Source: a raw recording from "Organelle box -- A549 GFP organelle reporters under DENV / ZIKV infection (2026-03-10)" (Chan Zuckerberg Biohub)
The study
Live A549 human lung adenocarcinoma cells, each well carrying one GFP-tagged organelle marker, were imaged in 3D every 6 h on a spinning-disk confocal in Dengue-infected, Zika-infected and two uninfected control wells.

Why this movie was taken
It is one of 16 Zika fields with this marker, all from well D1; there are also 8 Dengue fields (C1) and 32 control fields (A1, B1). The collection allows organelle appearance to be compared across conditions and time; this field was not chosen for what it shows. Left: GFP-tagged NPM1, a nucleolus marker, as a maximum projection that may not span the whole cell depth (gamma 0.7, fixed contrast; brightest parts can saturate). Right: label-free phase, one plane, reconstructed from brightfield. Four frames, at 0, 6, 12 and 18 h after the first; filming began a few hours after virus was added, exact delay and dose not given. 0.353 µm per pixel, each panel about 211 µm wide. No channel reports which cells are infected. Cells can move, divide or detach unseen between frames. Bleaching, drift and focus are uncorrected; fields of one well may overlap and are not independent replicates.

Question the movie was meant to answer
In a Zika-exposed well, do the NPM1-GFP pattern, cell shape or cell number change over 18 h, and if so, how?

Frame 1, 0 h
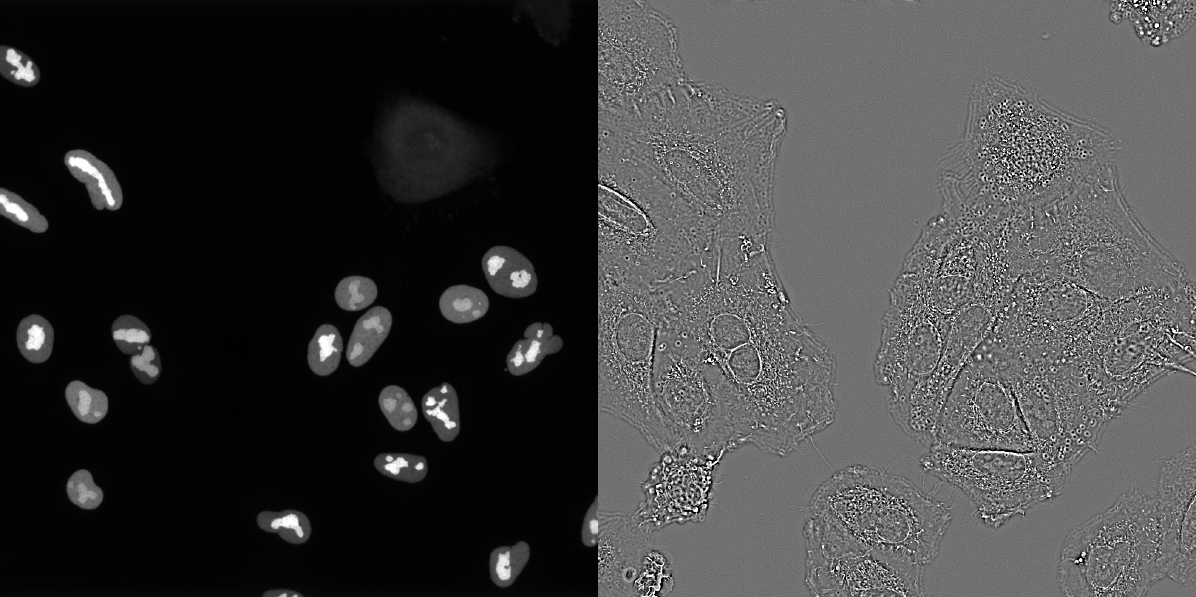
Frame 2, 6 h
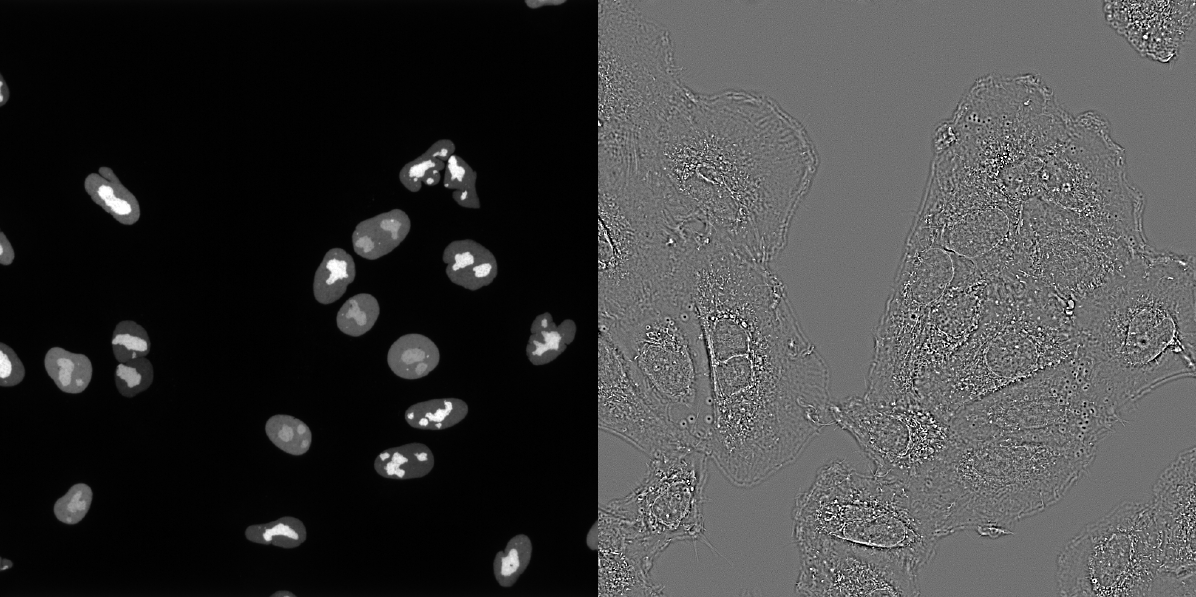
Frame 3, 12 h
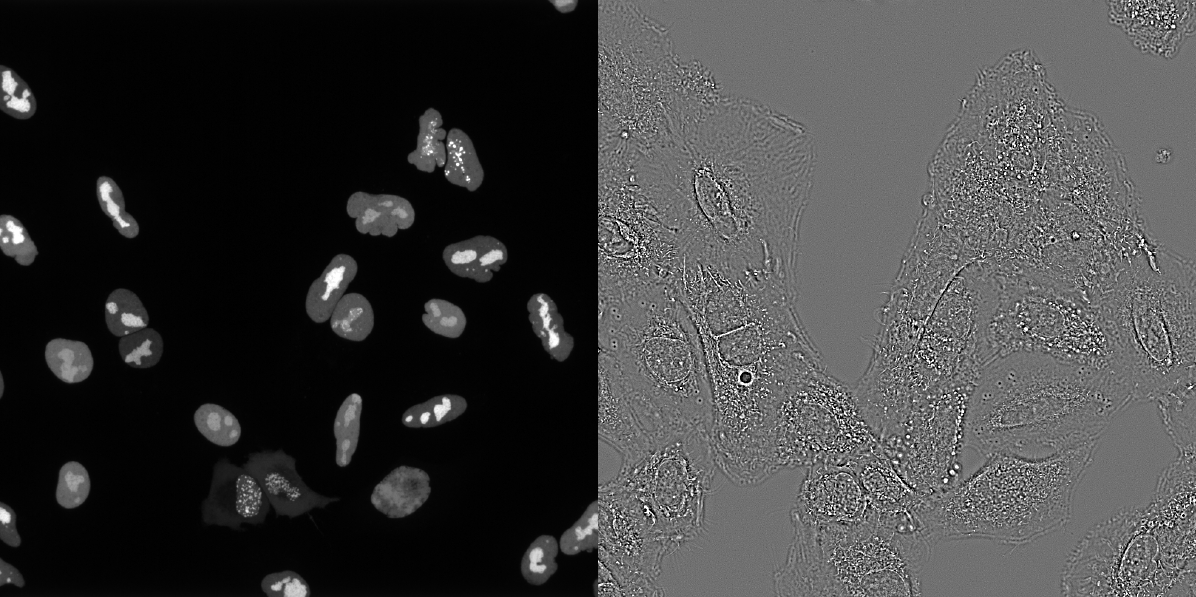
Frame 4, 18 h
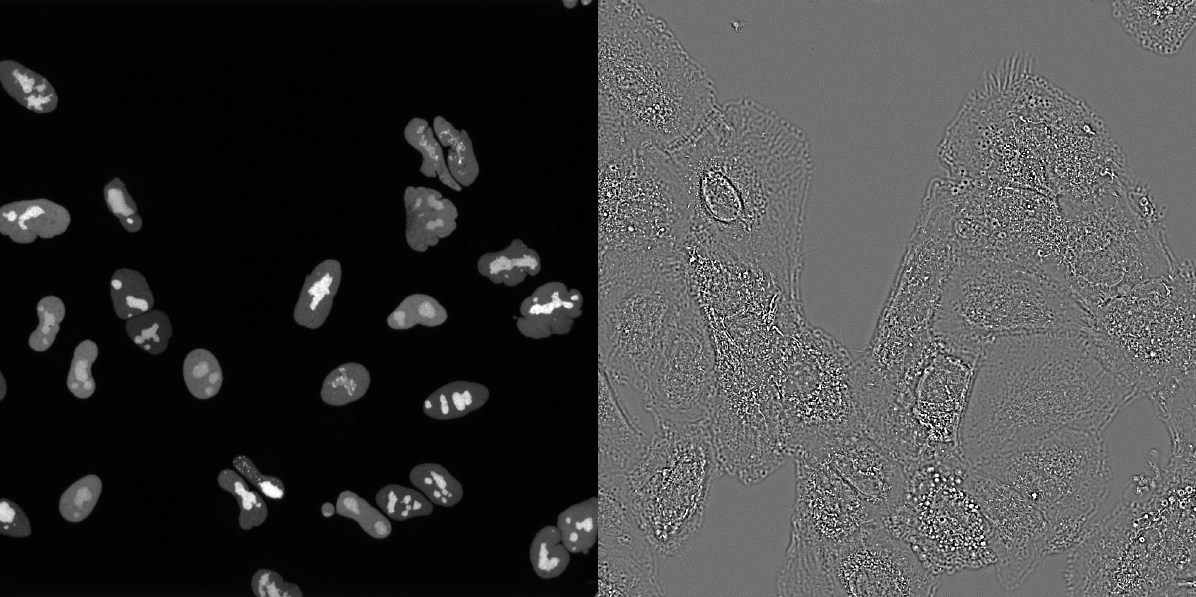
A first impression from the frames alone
Nucleoli rebuilt after mitosis then broke into fine foci in both nuclei together. Frames: the two nuclei hold large, bright nucleoli at 6 h. By 12 h both have only scattered fine foci over brighter nucleoplasm, and they have not recovered at 18 h. Knowledge: nucleologenesis normally runs from foci to large nucleoli, and inhibited rRNA synthesis can disperse or remodel nucleoli. Inference: this pair runs in reverse hours after rebuilding, so it is not simply late telophase. The joint change suggests a shared cytoplasm (binucleate after failed cytokinesis), altered rRNA transcription, synchronous entry into prophase that stalls, or infection. Nothing marks infection. My earlier comparison found no foci this fine in interphase nuclei of four uninfected fields.

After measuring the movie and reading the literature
Paired nucleoli crumble in a Zika-exposed well
In a well given Zika virus, two neighbouring nuclei that already held large nucleoli lost them together within six hours, the nucleolar protein scattering into fine grains and the nucleoplasm; counting the pair as one, 3 of 43 nuclei in three Zika fields and 0 of 45 in three control fields looked like this at 18 h, too few to show a difference, and neither infection nor cause was tested.

Limits first: nothing here marks infection, transcription, DNA or membranes, and the one available test of a link to virus, frequency against controls, did not reach significance: 3 of 43 nuclei in three Zika fields (pair counted once) against 0 of 45 in three control fields at 18 h, p = 0.11.

Nucleoli are normally rebuilt after division from many small foci into a few large bodies, which persist until the next prophase. One pair at the tip of the island breaks this order. At 6 h both nuclei hold large bright nucleoli; at 12 h both hold strings of fine grains in a brighter nucleoplasm; at 18 h the grains are dimmer and still present. About 55% of the NPM1 signal stood above nucleoplasm at 6 h and 15% at 18 h, while the pair's total was steady to 12 h and fell 15% after. Blurring or dimming the 6 h nuclei does not produce grains, and other nuclei in the field keep their texture. The maximum projection makes the number of foci uncertain but cannot explain the change.

The same field shows the normal alternatives. Early G1 daughters have foci throughout the nucleus and NPM1 in the cytoplasm, then large nucleoli 6 h later. A prophase-like nucleus is homogeneous and appears to have divided by the next frame. The pair resembles neither.

One lobed nucleus in ZIKV_7 passes from mesh to grains to net, though its nucleoplasmic NPM1 does not rise. A smooth nucleus in the main field becomes beaded without losing nucleolar share. ZIKV_15 gave no complete case, dengue was not opened, and field averages do not differ from controls. All strong cases are in lobed nuclei, and only 11 lobed control observations were available, so abnormal division without virus remains a serious rival.

I read this as interphase nucleolar stress of the transcription-shutdown type, with infection as cause about as likely as not. The nearest opened paper shows that RNase L activation in A549 disperses NPM1 without changing its amount, and that Zika lowers nascent RNA in the same cells. Zika also depletes nucleolar NPM1 in neural cells, and CDK inhibition makes live nucleoli fall into droplets within hours. What is left as new is the live, staged, joint timing, in one pair and one or two further nuclei. That the pair are sisters or share a cytoplasm is inferred; the 0 h cell at that site carries only half their signal.

The decisive test is Zika NS3 or dsRNA, EU and phospho-H3 in the same cells, in wild-type and RNase L-null A549, with blind scoring of all 56 fields, matched for nuclear lobing.

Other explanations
1) Nucleolar stress unrelated to virus, e.g. after abnormal division or DNA damage (about 30%, raised). For: the strong cases are all lobed, and only 11 lobed control observations were available, all normal; if 4 of 36 lobed observations are hits in Zika fields, 0 of 11 in controls is weak exclusion. Against: 32 of 36 lobed Zika observations stay normal; the third, weak nucleus is smooth.
2) Prophase entry or stalled prophase (about 7%). Against: prophase-like nuclei (main 12 h, U1_13 6 h) are homogeneous, and the main one appears to have divided by 18 h; the pair stays beaded at two time points 6 h apart. A stall is not excluded without phospho-H3.
3) Late telophase or G1 rebuilding, including an unseen second division (about 3%). Against: G1 daughters in this field have foci throughout the nucleus with cytoplasmic NPM1, then large nucleoli within 6 h; the pair has cytoplasm/nucleoplasm 0.01.
4) Artefact of focus, bleaching, projection or saturation (about 2%). A blur or dimming cannot make grains. The maximum projection can overlay foci from several depths and may miss depth, so foci count and total are uncertain; it cannot turn a compact body into separated grains while neighbours stay compact.
5) Early cell death (about 8%). No shrinkage or detachment of the pair by 18 h; later death not excluded.

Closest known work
Nearest: PMC13095223 (opened, passages read). RNase L activation in A549 represses Pol I/II/III transcription and disperses NPM1 and POLR1A (Fig. 4A-C caption); Zika at 24 h lowers nascent RNA in A549, partly without RNase L. Same: cell line, NPM1 dispersal at constant total, Zika as an activator. Differs: fixed cells, NPM1 shown after poly(I:C) and not Zika in the passages read. Left as new: live, staged and paired timing in a Zika-exposed well.
PMC5709411 (opened, passages read): Zika or capsid reduces nucleolar NPM1 in neural cells, E-positive only. Differs: cell type, fixed, loss of signal and territory.
PMC10723795 (opened, passages read): CDK inhibition disintegrates the granular component; live nucleolin-GFP shows small droplets in a diffuse pool. Same appearance and speed; differs: drug, RPE1.
PMC6785130 (not opened, search abstract): tick-borne encephalitis virus inhibits rRNA synthesis.
PMC12548426 (not opened, search abstract): Oropouche virus redistributes NPM1 and lowers Pol II.

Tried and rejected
Automated watershed over-splits lobed nuclei, merges the pair and gives false high indices in low-contrast fragments (e.g. ZIKV6 frame 1 at 145,363: 0.81); key nuclei were therefore measured in hand-set boxes. The index flags G1 speckled nuclei in controls (U2_2 0.71-0.73; U1_3 0.40, with cytoplasmic NPM1) and a prophase-like control nucleus (0.47), so it sees known cases but is not specific alone. Field-median CV shows no population effect.
My first draft said 'no non-dividing control nucleus did': true by count, but the difference is not significant. It also said many equally lobed control nuclei keep their nucleoli: only 11 such observations exist, so that is narrowed.

